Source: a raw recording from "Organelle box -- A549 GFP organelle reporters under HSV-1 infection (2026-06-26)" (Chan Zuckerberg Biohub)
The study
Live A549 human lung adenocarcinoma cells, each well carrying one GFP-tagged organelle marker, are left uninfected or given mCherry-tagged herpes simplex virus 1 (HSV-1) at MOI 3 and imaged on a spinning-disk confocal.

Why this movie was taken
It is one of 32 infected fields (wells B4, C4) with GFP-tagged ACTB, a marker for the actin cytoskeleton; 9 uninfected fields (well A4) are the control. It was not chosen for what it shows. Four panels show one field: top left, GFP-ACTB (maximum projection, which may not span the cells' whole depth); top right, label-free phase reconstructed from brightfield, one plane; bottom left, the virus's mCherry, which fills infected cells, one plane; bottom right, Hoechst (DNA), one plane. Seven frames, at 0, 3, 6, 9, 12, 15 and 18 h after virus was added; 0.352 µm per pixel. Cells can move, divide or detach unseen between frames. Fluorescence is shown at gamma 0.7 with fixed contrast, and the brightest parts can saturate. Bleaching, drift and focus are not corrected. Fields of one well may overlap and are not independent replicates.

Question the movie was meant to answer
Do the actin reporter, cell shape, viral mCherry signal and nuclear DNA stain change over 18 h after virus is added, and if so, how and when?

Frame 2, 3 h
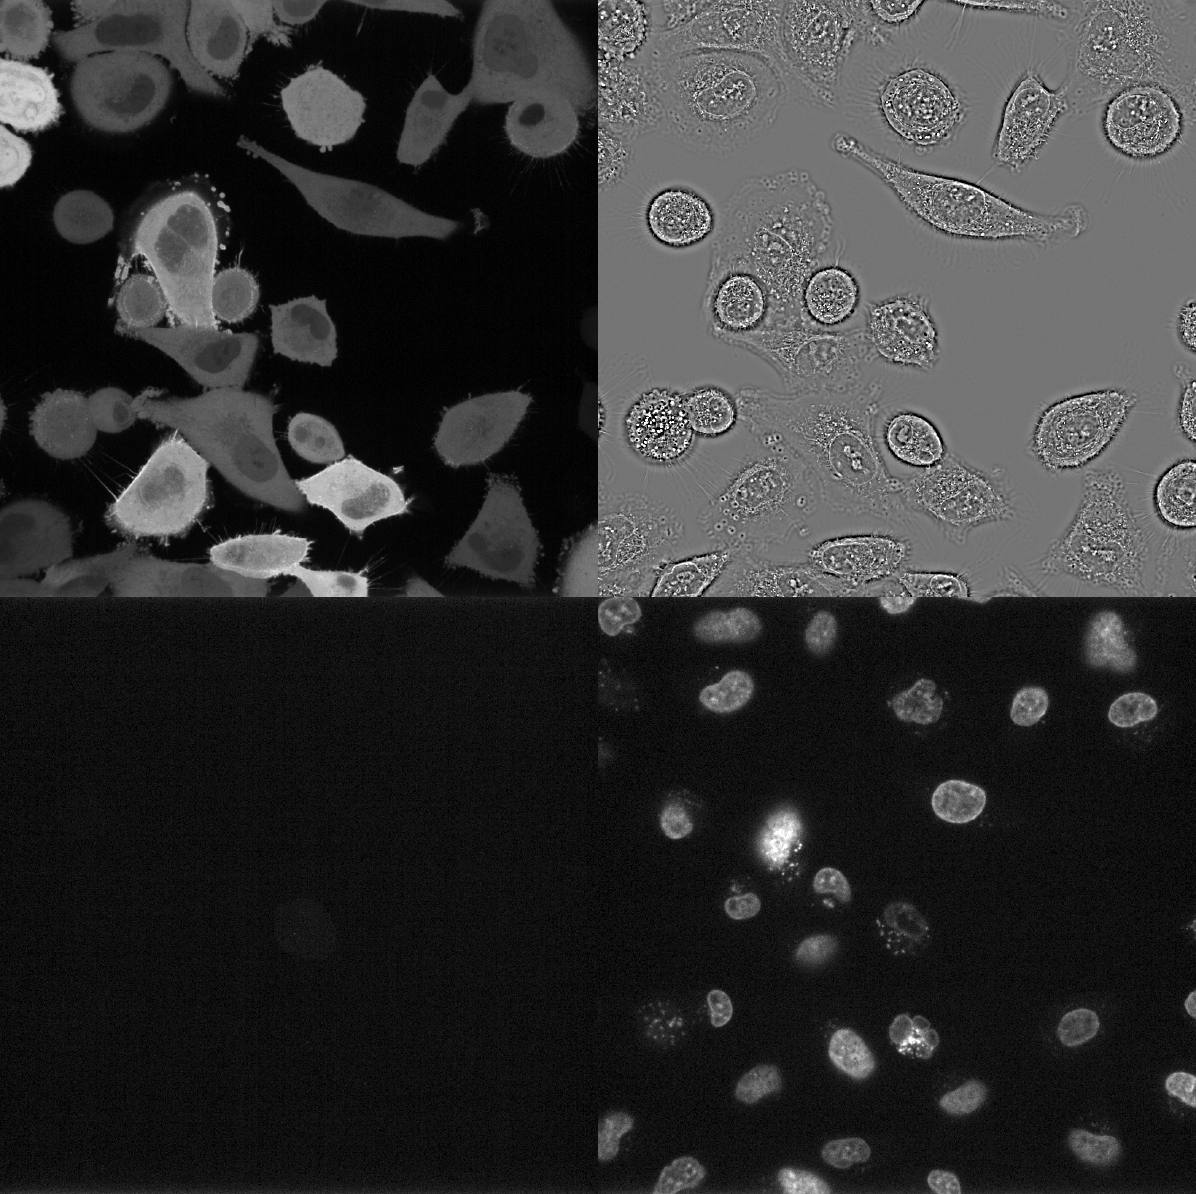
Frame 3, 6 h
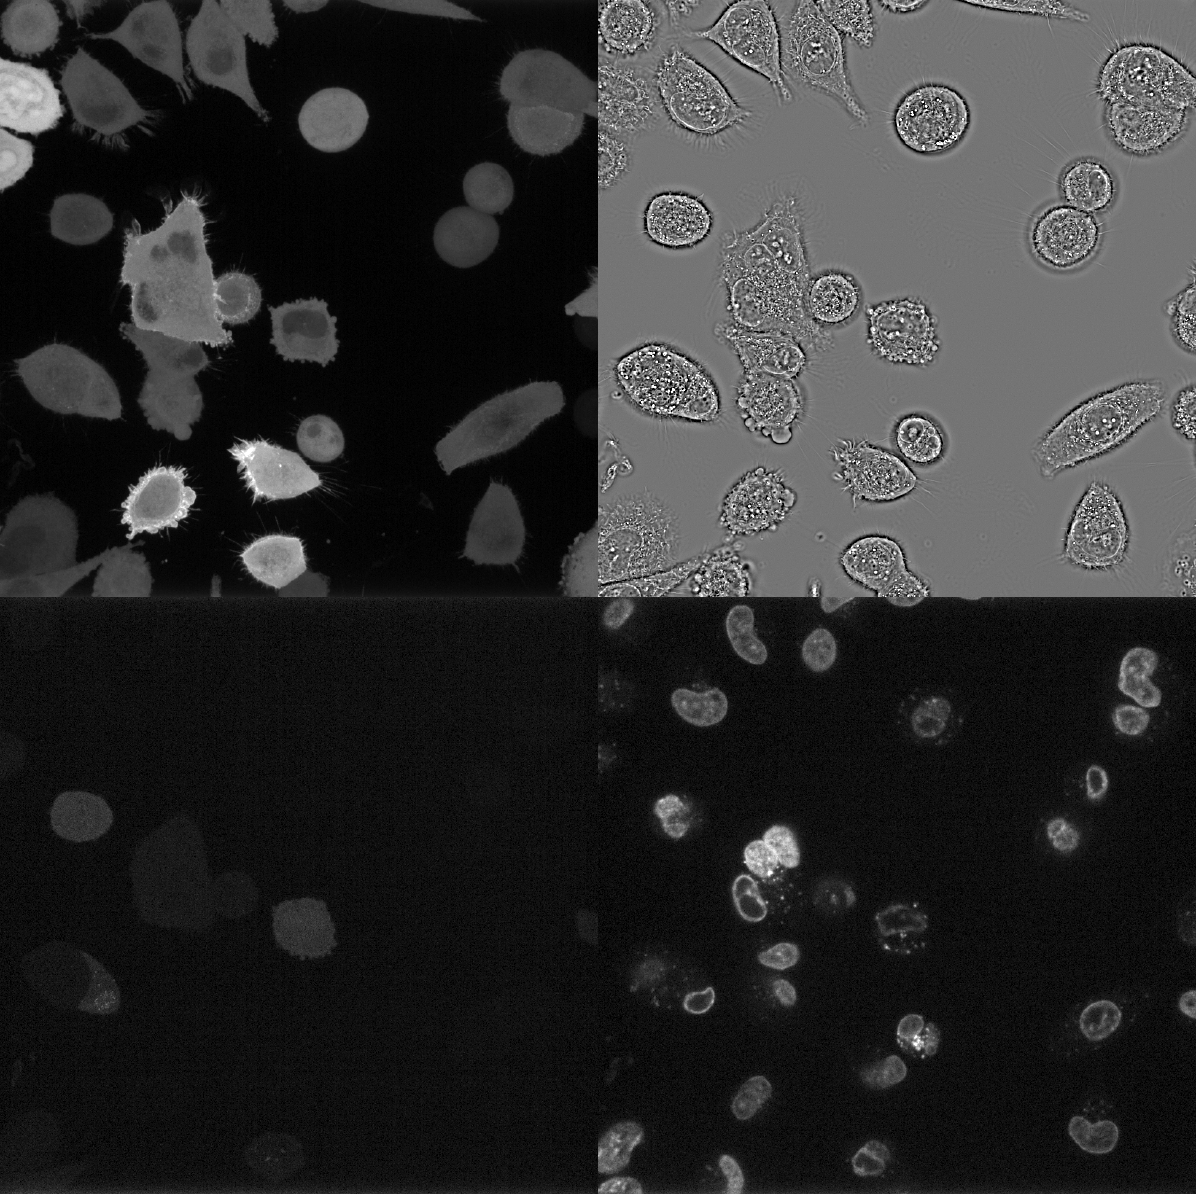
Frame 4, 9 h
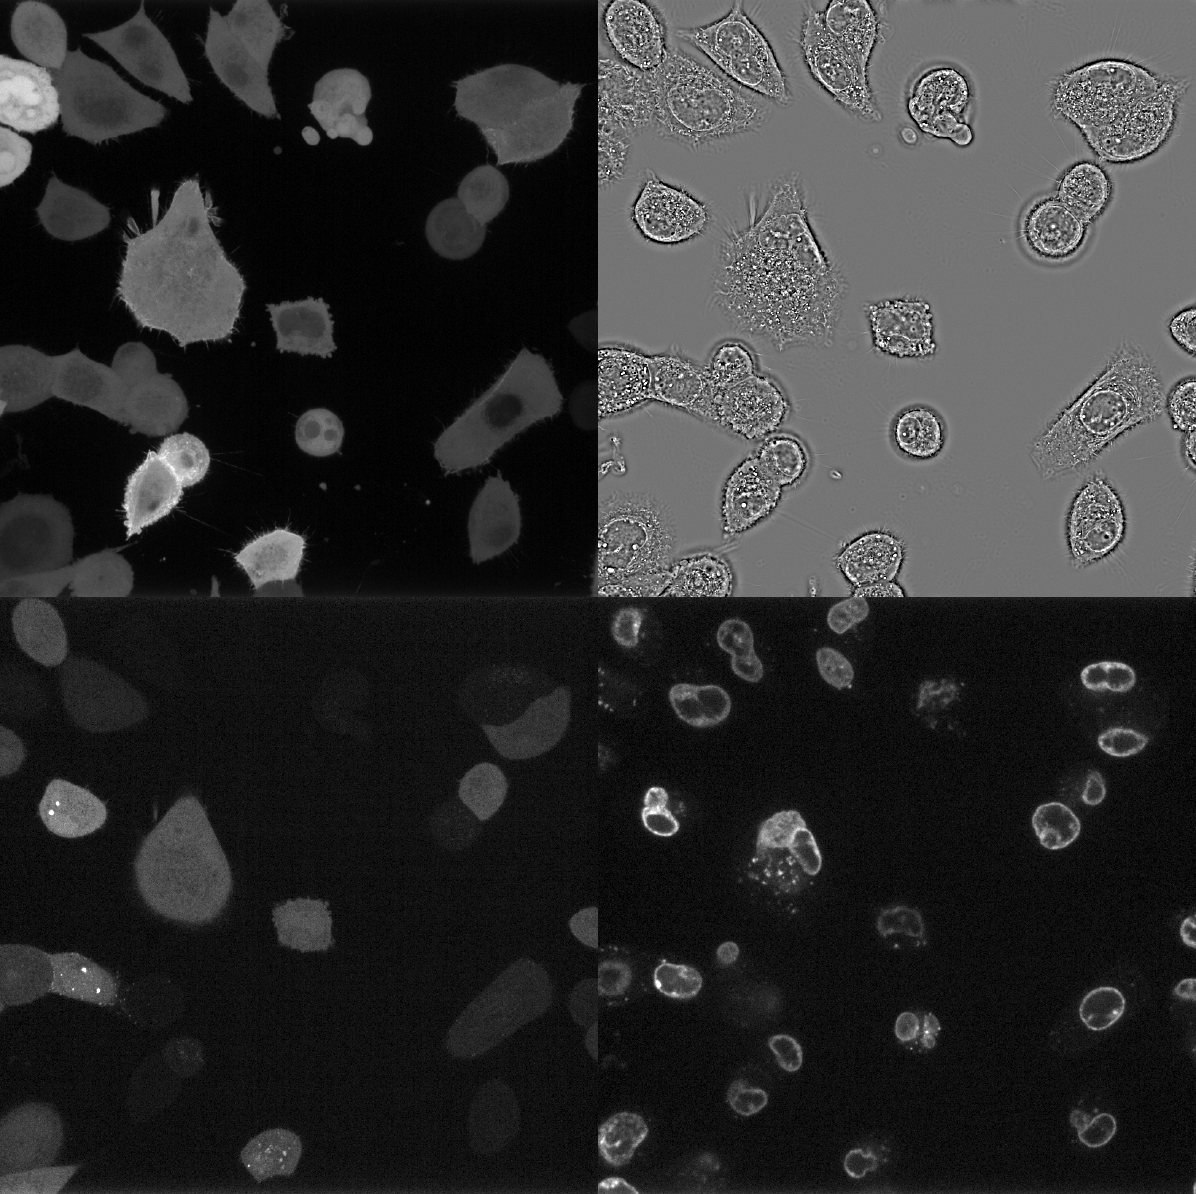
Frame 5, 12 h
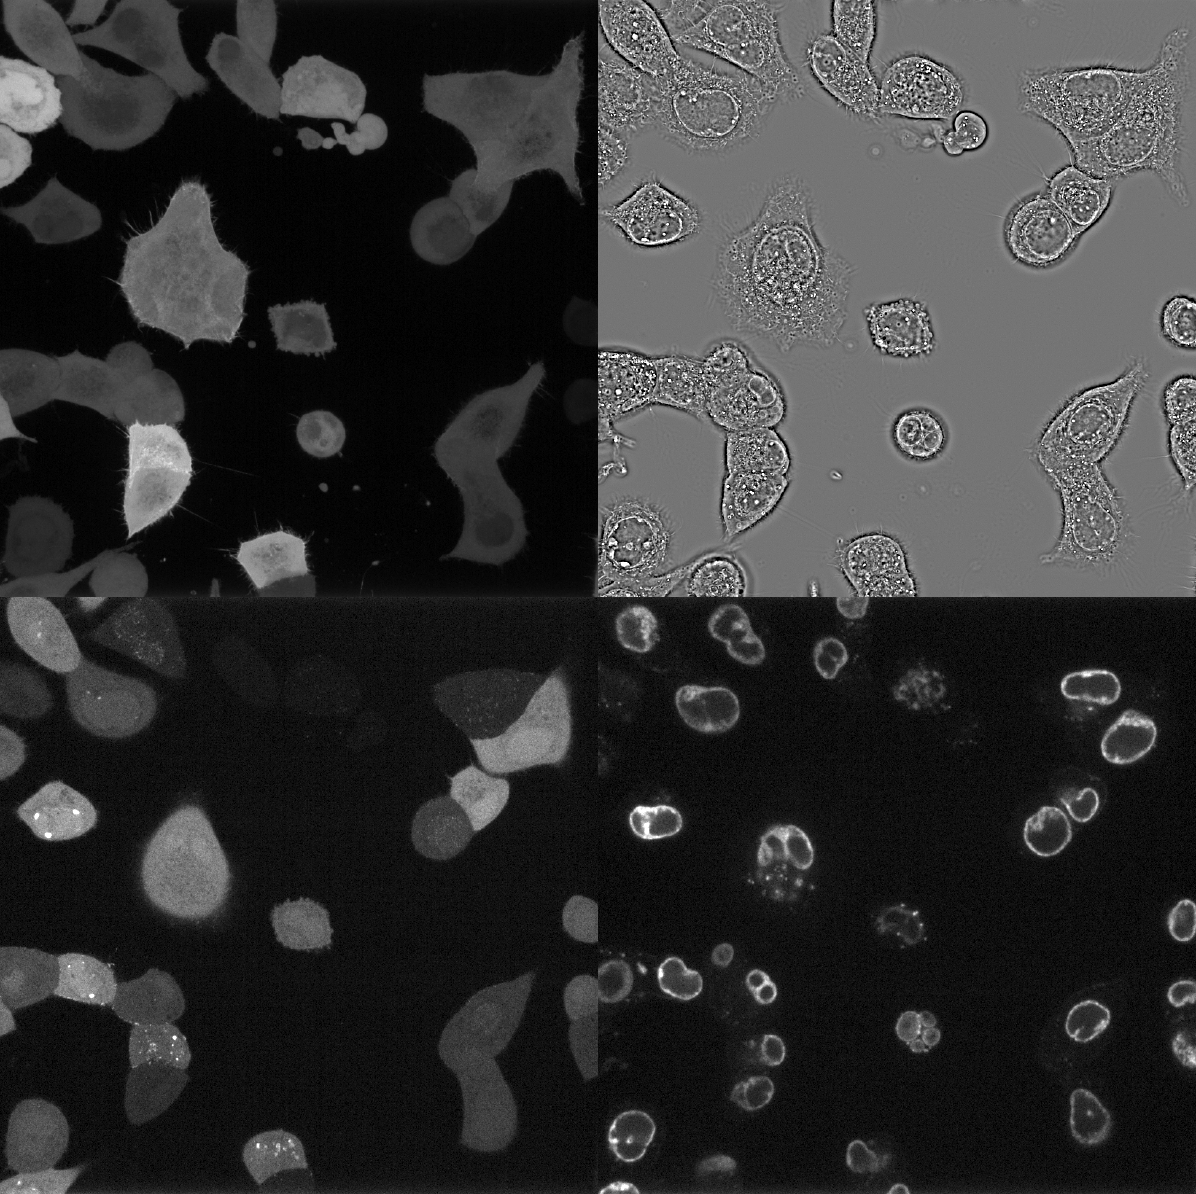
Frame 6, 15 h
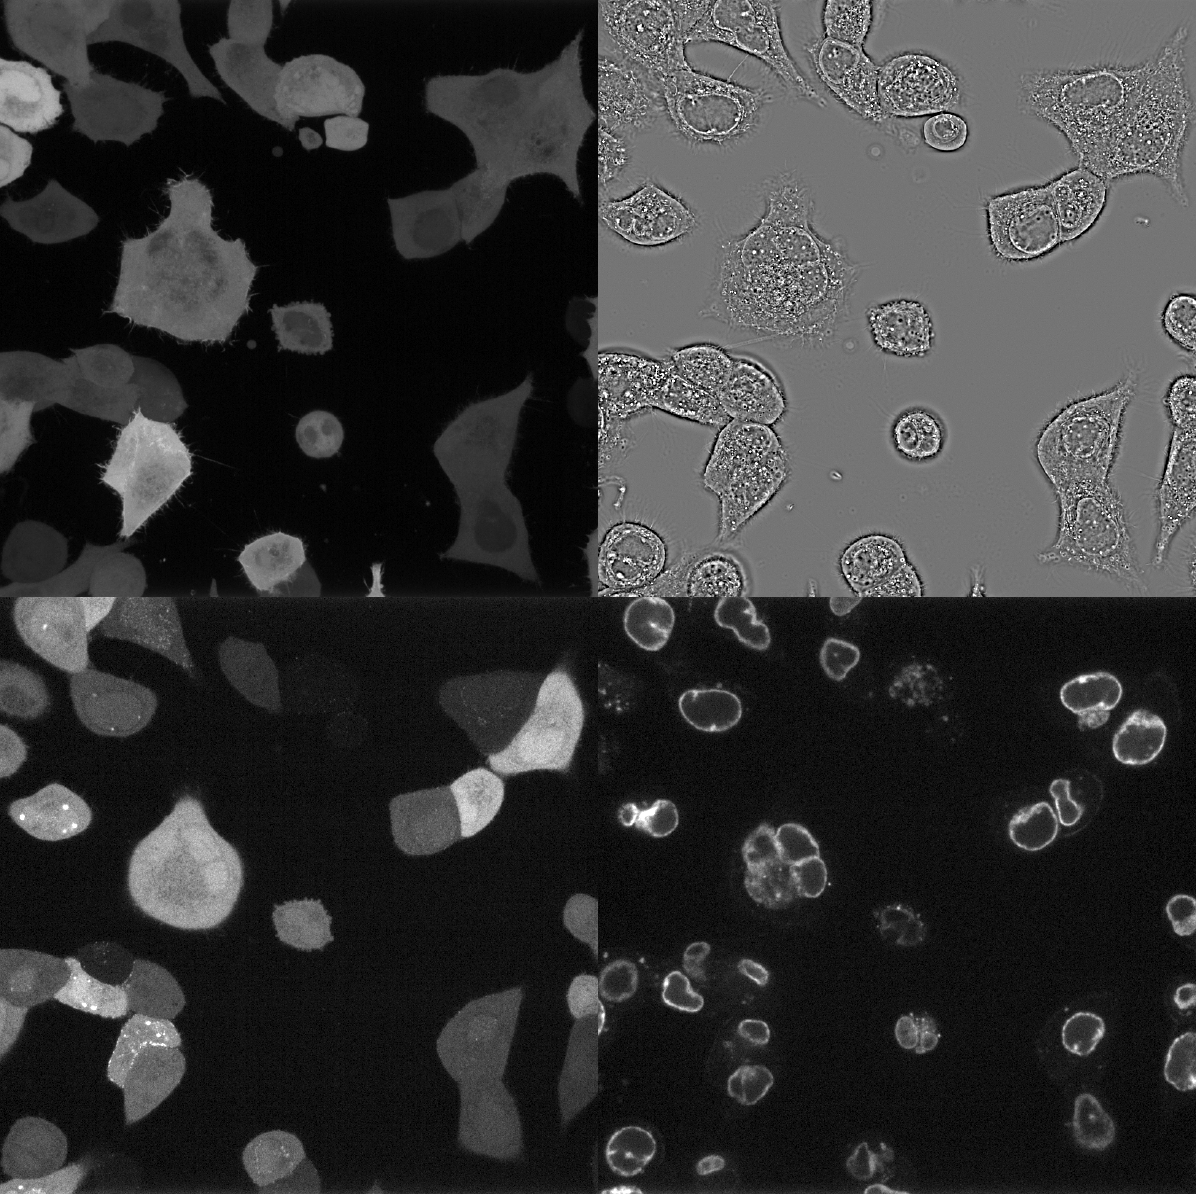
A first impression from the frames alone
Cells contract before visible viral mCherry, then re-adhere as mCherry rises. Frames: many cells round up or shrink at 3-6 h while mCherry is absent or faint. From 9 h several of the same cells flatten and extend points while mCherry climbs and nuclei are rimmed. The notes record that uninfected fields keep spreading and that other infected fields contract on a similar schedule. Known: HSV-1 rounding is usually described as a cytopathic effect that progresses with infection. Inference: a transient early signal, such as entry, tegument proteins, immediate-early products or something in the inoculum, may loosen adhesion, and the cell or virus may later restore it. mCherry maturation delay means low early viral expression is not excluded, and some of the area loss could be detached cells.

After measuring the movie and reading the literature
Herpes-exposed cells shrink early; a few re-spread
In all four herpes-exposed fields examined, lung cancer cells lost spread area over the first 6-9 hours, beginning before the virus's red marker could be seen, and a few cells later grew partly back, but what caused either change was not tested.

Tests that could not be run come first: no mock or virus-free inoculum, inactivated virus, protein-synthesis block or adhesion stain exists here, and the record does not say how the uninfected well was handled. Cause and mechanism are therefore untested.

What is seen: cells lost spread area in 4 of 4 infected fields from two wells, and in 0 of 2 opened uninfected fields, which expanded. In the main field the phase footprint fell from 0.777 to 0.457 of the field by 9 h and ended at 0.527. Three GFP thresholds agree, and phase texture, a rounding proxy, rose only in infected fields. Lost cells add to the main-field loss (nuclear count 34 to 27), but B4_6 shrank with its nuclear count unchanged.

The start of contraction precedes visible mCherry: at 3 h only about one cell in the main field is positive. By 6 h a quarter of cell area is positive, so later contraction overlaps reporter onset. Only 1 of 5 tracked cells has a valid starting area; it shrank from 1128 to 438 µm² by 6 h at background mCherry.

Re-spreading is weaker. Of 5 tracked cells, 2 enlarged within their own outline, 1 kept shrinking and 2 merged with neighbours. One two-cell object also enlarged, 1026 to 1839 µm². The most striking bright-GFP object gains nuclei and is probably a syncytium. Field-wide regain is about 22% of the loss in the main movie, 26% in B4_6, 10% in B4_0 and none in C4_14. Against a link to mCherry: the earliest-positive cell never re-spread, and one cell was already enlarging at almost background signal.

Could the display have made it? A maximum projection may blur cell height and hide thin edges, and one-plane phase depends on focus, so exact areas are soft. The large fall is in both panels, and uninfected fields at the same settings go the other way. Phase halos round cells would, if anything, inflate the mask (inference). Three-hour sampling and merged outlines limit the re-spreading claim more seriously.

I put infection-driven contraction at about 60% and an inoculum or medium effect at 30%. The nearest opened paper, PMC6249643, describes shrink-recover cycles for vaccinia and HSV-1 effects in HeLa from 8-10 h; PMC5215335 ties HSV-1 proteins to focal adhesions. What remains new is a modest time course in A549 cells: a new case of a known kind.

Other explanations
1. Inoculum or medium effect that wears off, about 30%. For: field-wide, starts before mCherry, hits an mCherry-poor cell. Against: builds over 6-9 h, recovery incomplete. Untestable here; mock treatment of the uninfected well is not stated.
2. Detachment as the sole cause, about 5%. For: main nuclei 34 to 27. Against: B4_6 nuclei 35 at 0 h and 37 at 9 h while phase area falls 0.823 to 0.606; the one cell with a valid 0 h area shrank. Nuclear counts are one-plane proxies.
3. Re-spreading is fusion, contact or clustering. For: central syncytium; most late outlines merge. Against: left small cell and right cell A enlarge alone by 9 h, and the upper-right object enlarges before others touch it. Share not measured.
4. Focus, bleaching or display, under 3% for the contraction.
5. Mitotic rounding, under 3%. Mitoses in uninfected fields show condensed DNA; the inspected rounded infected cells do not.

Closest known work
Nearest opened: PMC6249643 (keyword passages). Live label-free imaging; vaccinia shrinks and recovers, and it cites earlier vaccinia work with early rounding and late flattening. HSV-1 in HeLa (MOI 10) showed cytopathic effect from 8-10 h and no volume oscillation; sampling for HSV-1 was 0 then 8 h, so an earlier contraction could be missed. 
PMC5215335 (opened): HSV-1 pUL7-pUL51 localises to focal adhesions; mutants give smaller, rounder cells at 8 h and faster rounding by 16 h. Same: HSV-1 affects adhesion and shape. Different: fixed fibroblasts; at 8 h wild-type-infected cells keep focal adhesions, which does not match a general 6-9 h contraction.
PMC5850386 (opened, keyword passages): cytoskeleton review; no such HSV-1 sequence in passages seen. PMC2882321 and PMC13011426 (opened, keyword search without match). PMC5686157 (abstract only): mouse cytomegalovirus M25 and rounding.
Left as new: an A549 time course of contraction at 3-9 h with partial regain in some cells.

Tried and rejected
Area or roundness against mCherry across isolated objects: 3-9 per frame, inconsistent signs (e.g. main 3 h rho -0.8, p 0.1; B4_6 12 h rho 0.9, p 0.04), uncorrected and not used. The 5-SD positive-area fraction fails at 6-9 h in C4_14 and B4_6, where dim-GFP cells contaminate the background. Frame-1 areas above 11,000 µm² and several late areas are merged outlines, excluded. The right-hand pair summed 1307 to 1645 µm² from 6 to 18 h, but the cells touch from 12 h, so it is not counted as single-cell recovery. A folder 'other7' was present that I had not opened; it behaves like an uninfected field but its identity is unknown, so it is not counted; my first draft used its value in a control range, now removed. My first draft's '40% of re-spread is fusion' was unmeasured and is withdrawn, as is the claim that the upper-right pair lost its halo before contacting others. Searches found no report of this HSV-1 sequence; they match titles and abstracts of open papers only.

